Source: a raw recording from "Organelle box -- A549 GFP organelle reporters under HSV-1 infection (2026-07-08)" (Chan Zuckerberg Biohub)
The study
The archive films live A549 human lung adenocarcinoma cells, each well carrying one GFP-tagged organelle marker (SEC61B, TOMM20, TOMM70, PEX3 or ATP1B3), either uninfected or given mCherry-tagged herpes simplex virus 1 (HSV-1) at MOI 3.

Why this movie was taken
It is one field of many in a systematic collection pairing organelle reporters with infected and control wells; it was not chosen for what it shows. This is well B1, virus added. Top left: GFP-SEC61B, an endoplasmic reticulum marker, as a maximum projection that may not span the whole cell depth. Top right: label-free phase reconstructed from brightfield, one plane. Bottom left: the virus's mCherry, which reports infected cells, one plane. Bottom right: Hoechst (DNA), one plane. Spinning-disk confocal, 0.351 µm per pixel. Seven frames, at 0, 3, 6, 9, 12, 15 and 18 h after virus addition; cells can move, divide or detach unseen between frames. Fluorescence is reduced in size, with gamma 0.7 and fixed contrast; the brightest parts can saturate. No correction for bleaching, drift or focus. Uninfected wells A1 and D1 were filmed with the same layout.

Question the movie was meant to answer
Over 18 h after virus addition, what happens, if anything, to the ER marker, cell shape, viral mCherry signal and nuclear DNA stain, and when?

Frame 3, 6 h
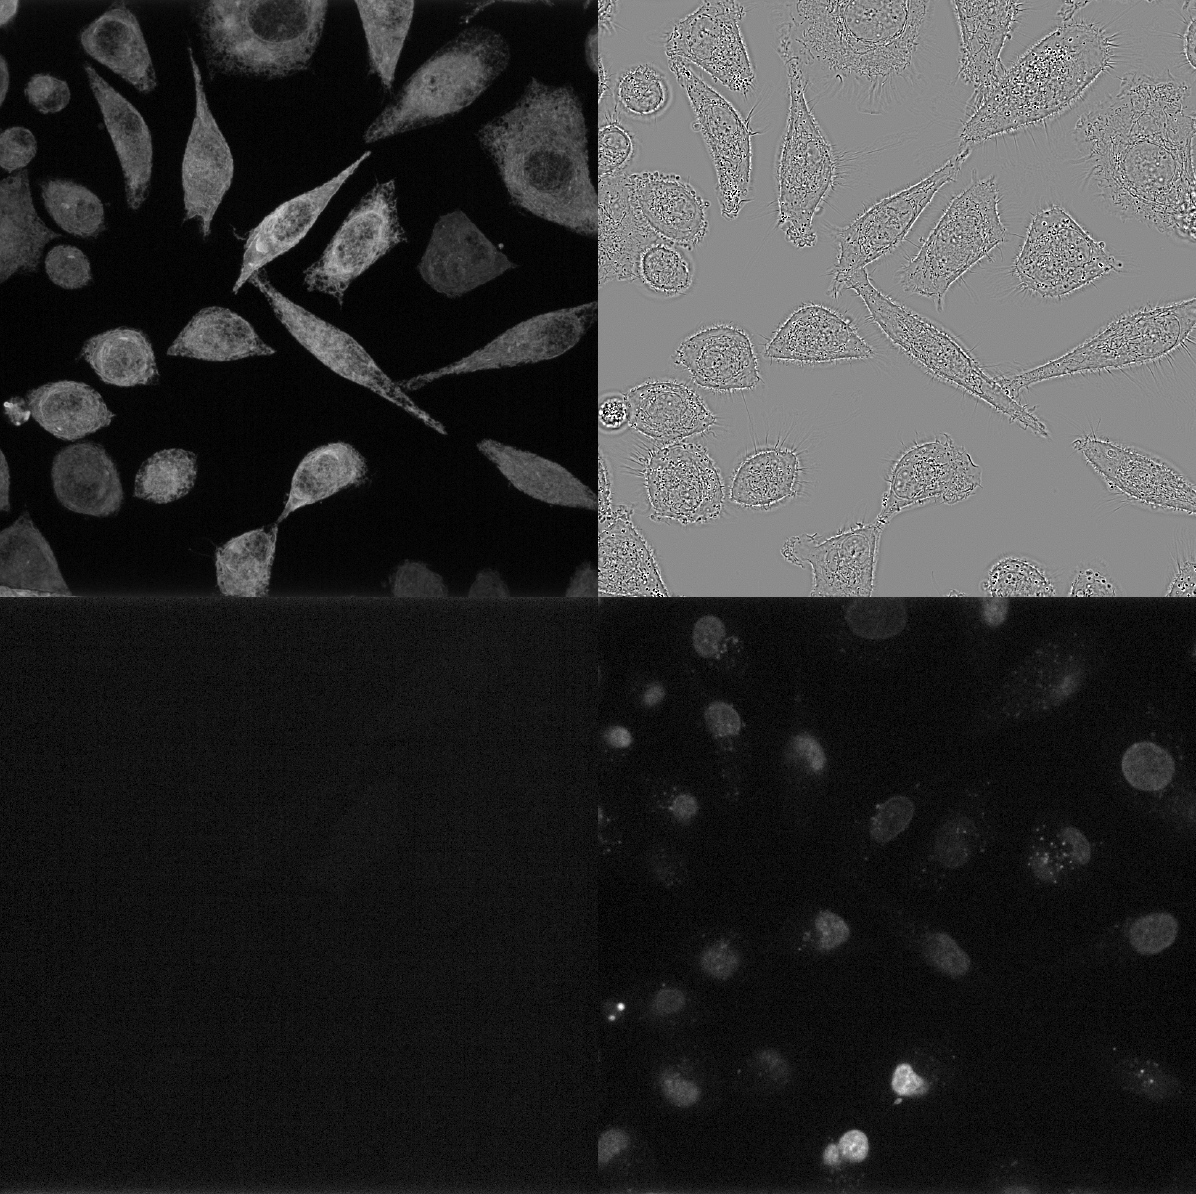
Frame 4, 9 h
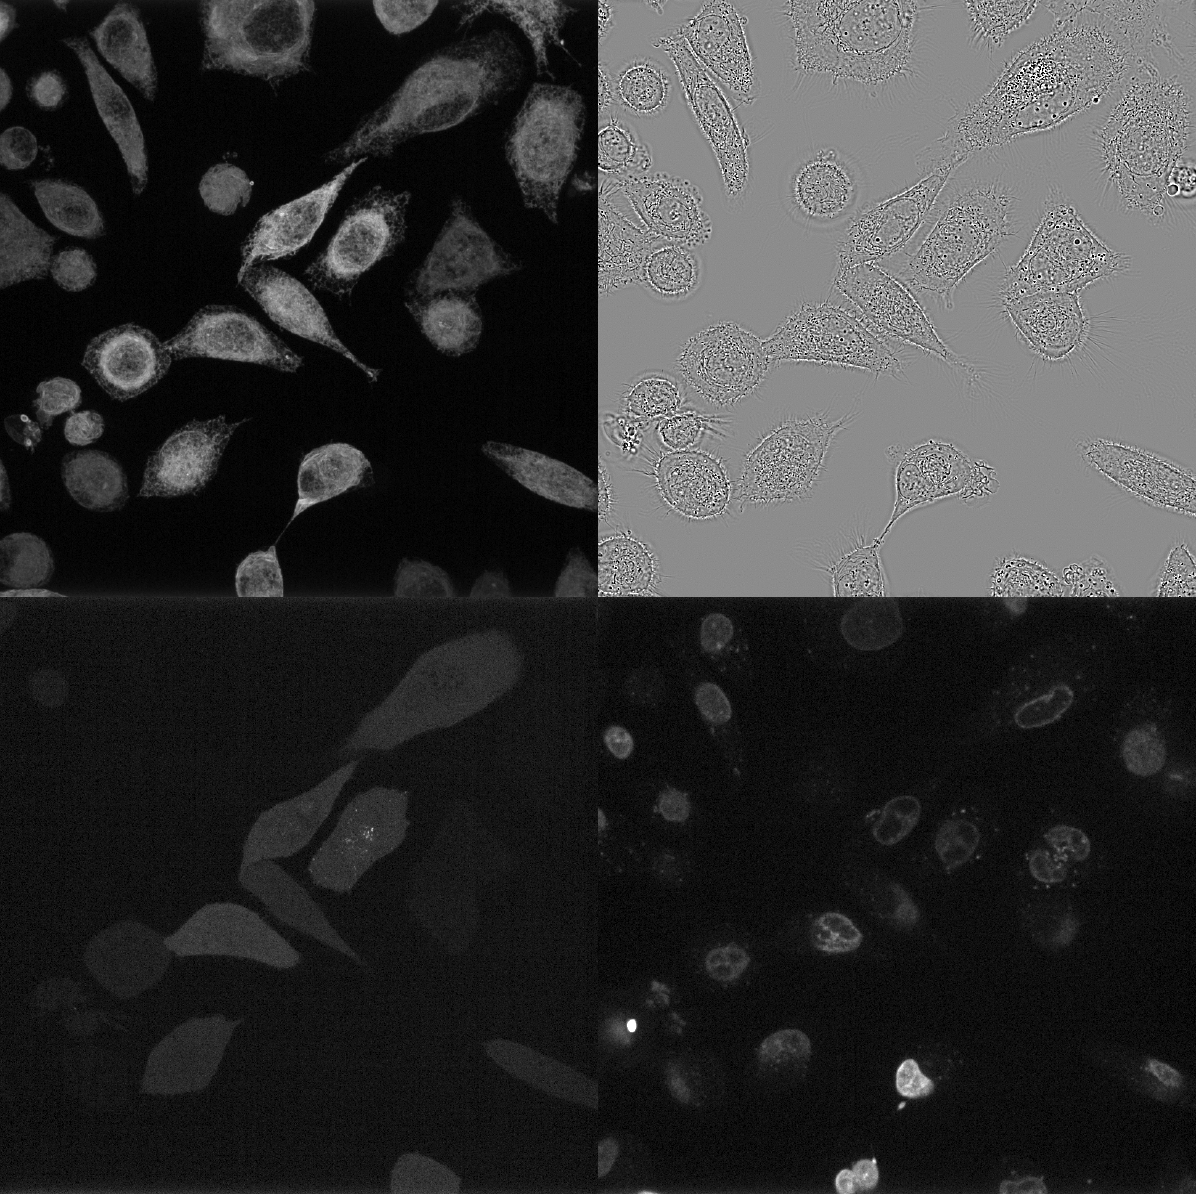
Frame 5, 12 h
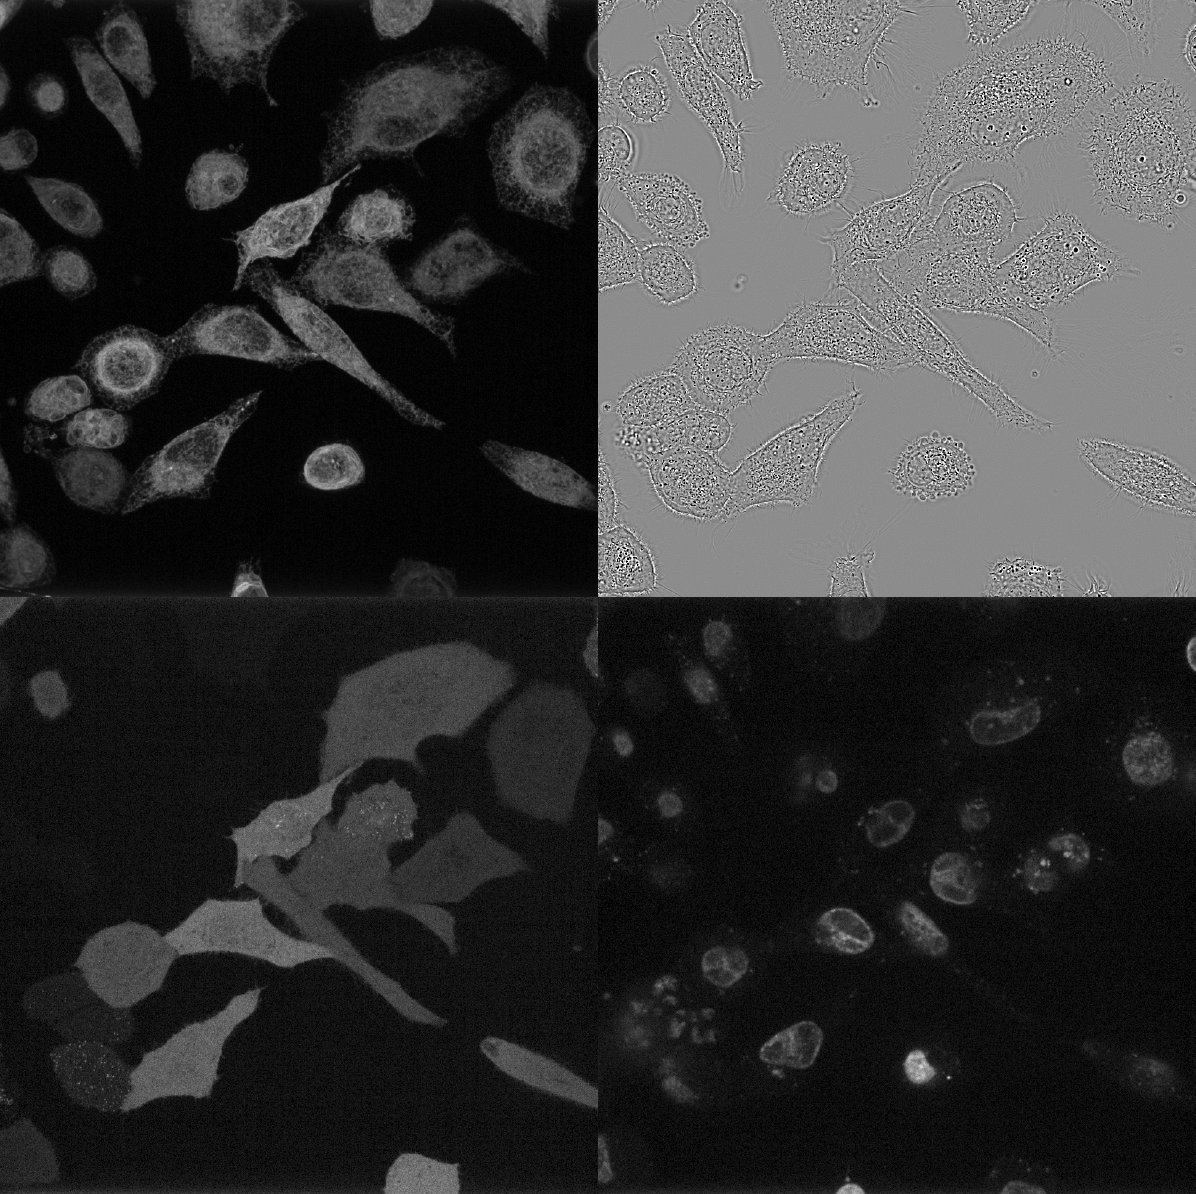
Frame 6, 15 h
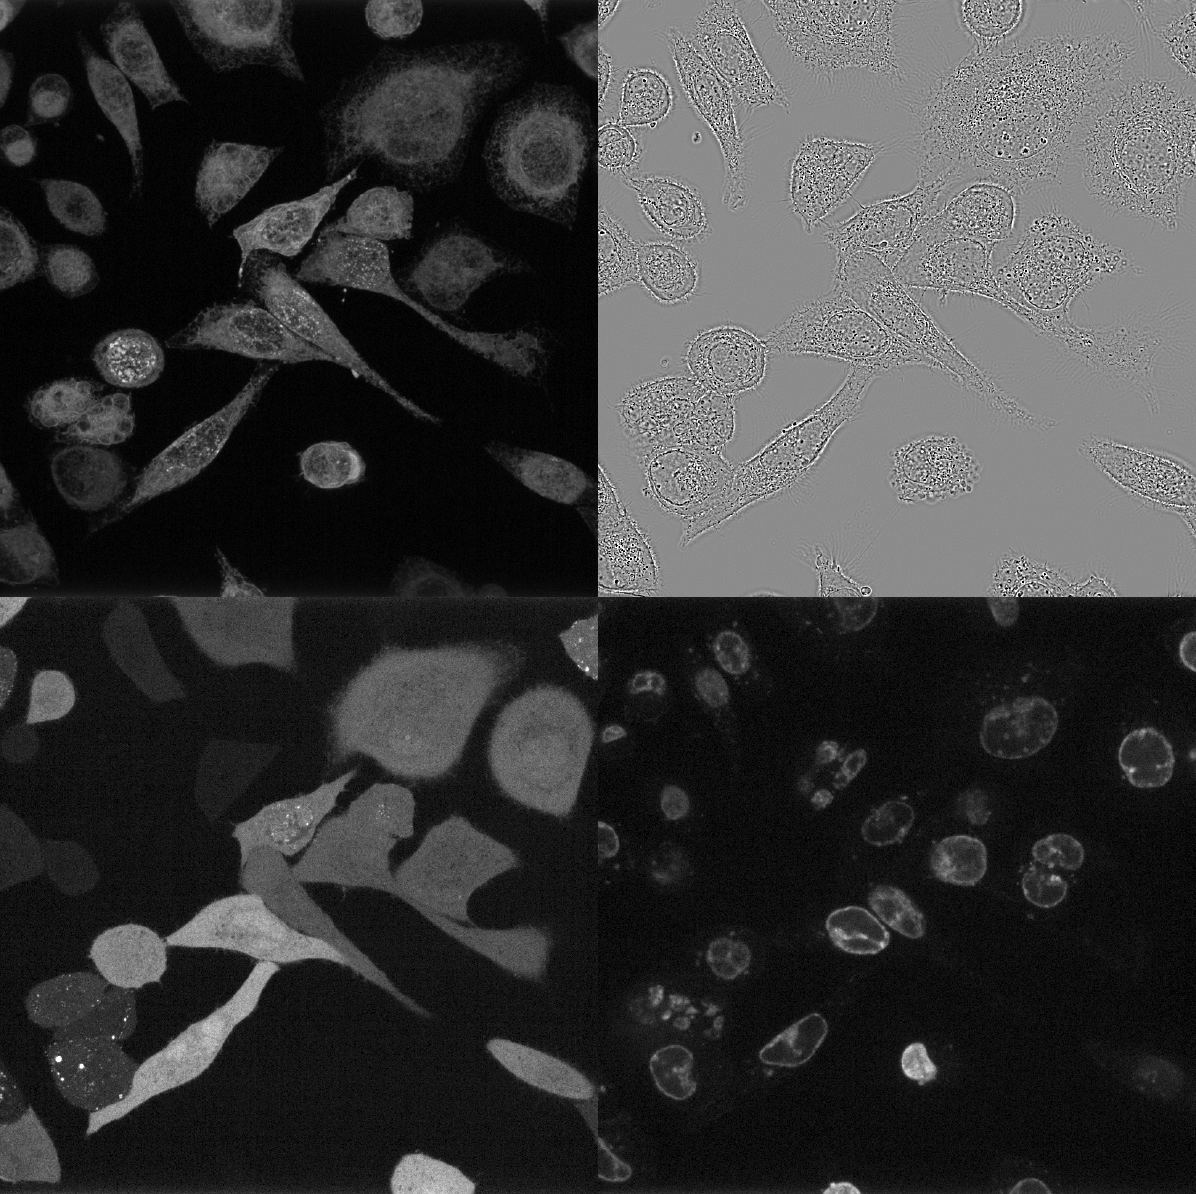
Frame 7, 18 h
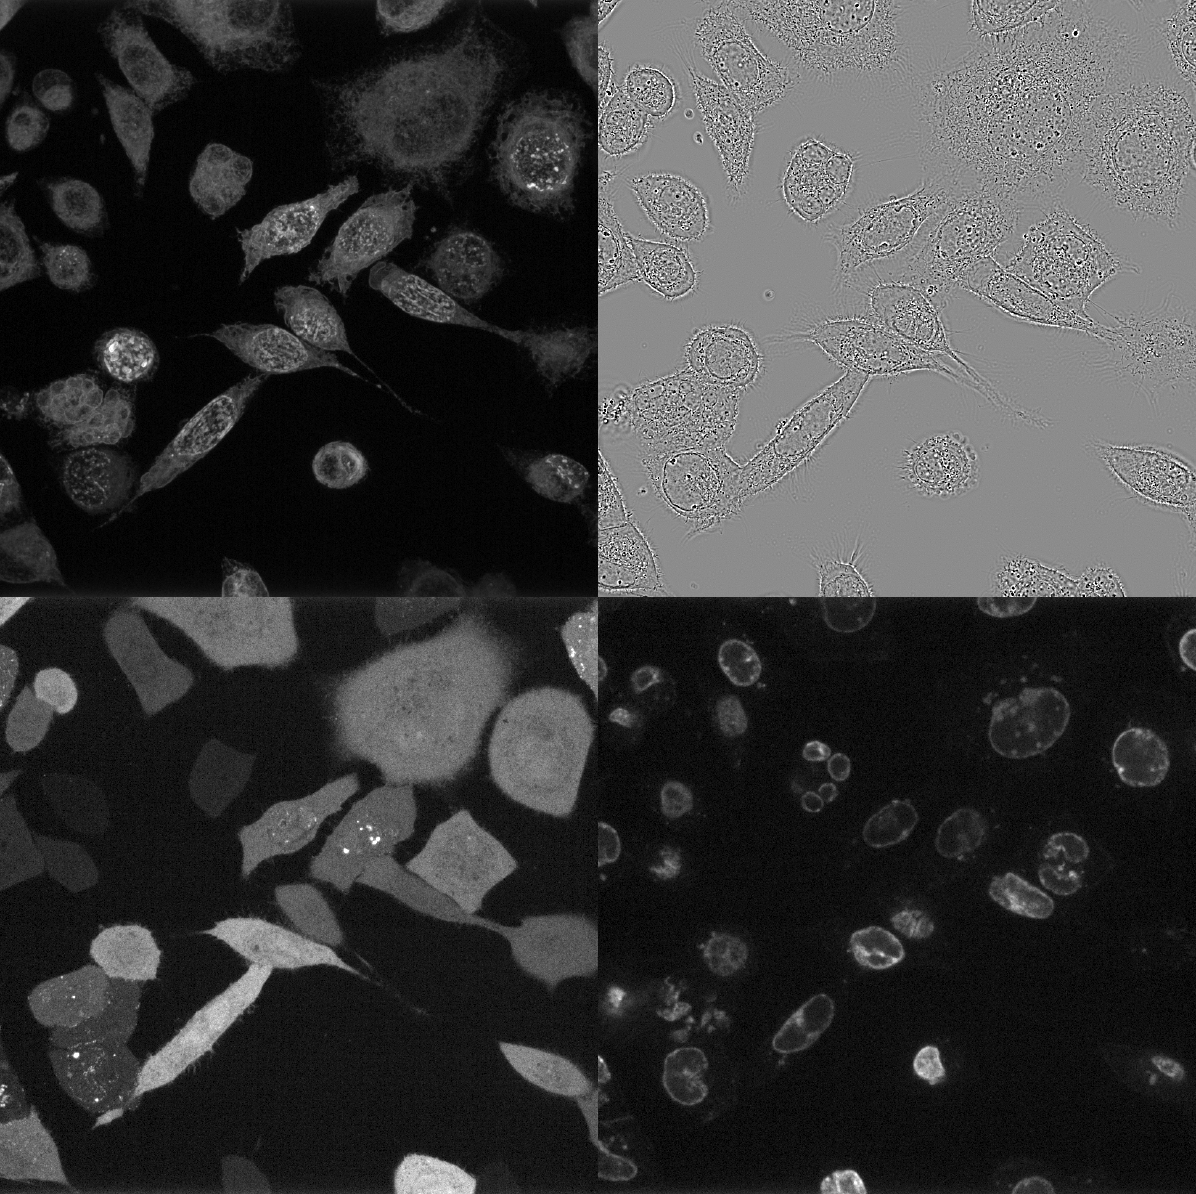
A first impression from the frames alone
Late SEC61B clumping confined to the nuclear outline and not ranked by viral mCherry level. Seen: coarse SEC61B clumps lie over nuclei in five or six cells at 15 h and about a dozen at 18 h. The broad round cell keeps its peripheral mesh, the huge flat cell has similar mCherry but no comparable clumps, and a dim cell has them. Summarised comparisons: absent from uninfected fields, repeated in two other virus-treated fields. Known: HSV-1 capsids bud through nuclear membranes, which can fold and proliferate when Us3 is missing. Inference: an ER membrane protein is gathering in nuclear-envelope folds or ER pressed against the nucleus at a late stage that total reporter level does not capture. ER stress, glycoprotein load or aggregation of the tagged protein are alternatives.

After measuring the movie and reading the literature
ER marker clumps over nuclei late in HSV-1
Eighteen hours after herpes virus was added, a marker of the endoplasmic reticulum had gathered into bright clumps over 38 of 125 measured nuclei in four infected fields and 0 of 76 in two uninfected fields.

What cannot be tested here comes first: there is no depth, no envelope marker, no second ER marker and no replication block. So the cause of the clumps, and whether they are nuclear-envelope folds, is open.

What is seen is clear. Late after virus addition the ER marker SEC61B forms bright clumps and short strands over the nucleus: about six cells at 15 h and a dozen at 18 h in this field. The same look recurs in all three other infected fields opened, from both infected wells, and is absent late in both uninfected fields opened. A score normalised to each cell's perinuclear ER marks 38 of 125 infected nuclei at 18 h and 0 of 76 controls. The cutoff was set from those controls, an earlier score flagged 20 of 77 control nuclei, and a few positives are debris or a vesiculated cell.

In the 38 positive nuclei the clumps fill the Hoechst outline evenly and fade within about 2-3 µm outside it, although selection by nuclear signal favours that. Membrane on the nuclear surface, or ER pressed to it, is the best reading. A maximum projection cannot make bright clumps from nothing, and controls were projected the same way, but it can lay ordinary ER over a nucleus, more so in rounded cells.

The reader's claim about mCherry holds only narrowly. Final level is a weak predictor (rho 0.20); earlier level is somewhat better (rho 0.39 at 12 h). Appearance time is stronger in tracked nuclei: clumps in 16 of 30 lit by 12 h and 1 of 20 lit later, and this persists with final level held constant (r = -0.44). Exceptions are real: the huge flat cell is lit by 9 h without clumps, the broad cell lights later with strong clumps, two clumped cells show no visible mCherry, and field C1_12 shows little difference (2/4 vs 3/7). Onset is an intensity threshold and tracking used 3-h steps.

In print, HSV-1 enriches the ER protein VAPB at the nuclear envelope (PMC6406291), ER condensation at the rim is cited as known (PMC9262197), and KSHV gives VAPA puncta through nuclei (PMC12548478). The UL34-ER paper could not be read. What remains new is the discrete SEC61B clumps and their timing in single live cells. I judge this a repeatable new case of a known kind.

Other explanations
(1) Ordinary ER above or below the nucleus, gathered as cells contract or under ER stress. For: a projection cannot exclude it; infected cells are more rounded than controls; rounded, apparently mitotic control cells also show bright ER strips. Against: spread cells have clumps, and signal falls steeply outside the outline. 0.25.
(2) Aggregation of the tagged marker. For: only one ER marker; large bright blobs occur in some cells, including a control cell at 0 h. Against: those blobs lie outside nuclei and look different; dim-GFP cells also clump. 0.12; untested.
(3) Dying or fragmented cells. For: some scored positives are debris or vesiculated. Against: the clumped cells viewed mostly have continuous Hoechst rims. 0.06.
(4) Imaging artefact: saturation, bleaching, focus or bleed-through. Against: 99.9th percentile GFP 163 of 255 at 18 h; controls with the same layout and contrast lack it; median pixel correlation with mCherry -0.05 and Hoechst 0.02, a weak test because those are single planes against a GFP projection and no positive case was run. 0.02.

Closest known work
Nearest opened for HSV-1: PMC6406291 (passages). ER protein VAPB rises at the nuclear envelope (NE:ER 1.18 to 1.80 by 16 hpi), partly overlapping pUL34. Same: an ER membrane protein enriched at the nucleus late. Different: fixed cells, rim enrichment, another protein. LEFT AS NEW: discrete SEC61B clumps over the nuclear face in live cells, and their single-cell timing.
Nearest in appearance: PMC12548478 (opened). KSHV lytic cells gain VAPA-positive loops, puncta and tubules through the nucleus, read as Type-II nucleoplasmic reticulum; other virus and marker, 72-96 h.
PMC9262197 (opened): states that ER condensation around the nuclear rim in HSV-1 is known, citing Maeda 2017 on UL34 and ER architecture. That paper (PMC5446647) is not in the open collection, so it is unread and may already show this.
PMC6107581 (opened): HSV-1 recruits CHMP4B to rim puncta not associated with calnexin; CHMP4 depletion gives UL34/lamin puncta and inner-membrane invaginations.
PMC6080407 (opened): continuity of ER, Golgi and perinuclear space by EM. PMC7948757 (opened): time-staged reporter HSV-1; returned passages do not describe SEC61B clumps. PMC6681629 (not opened; abstract only): Us3 mutants proliferate nuclear membranes.

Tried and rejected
Granularity relative to local GFP alone: 20/77 control nuclei flagged at 18 h, because nuclei are dim; replaced by normalising to perinuclear GFP, a choice made after seeing the controls. Bleed-through: no pixel correlation, weak test. Nuclear size: rho 0.19, p = 0.18. mCherry growth 15-18 h: rho -0.27, p = 0.01, n = 88, in line with earlier-lit cells having slowed. Level among cells lit at 9 h: rho -0.31, p = 0.30, n = 13. A longer combined script returned nothing and was rerun as checks.

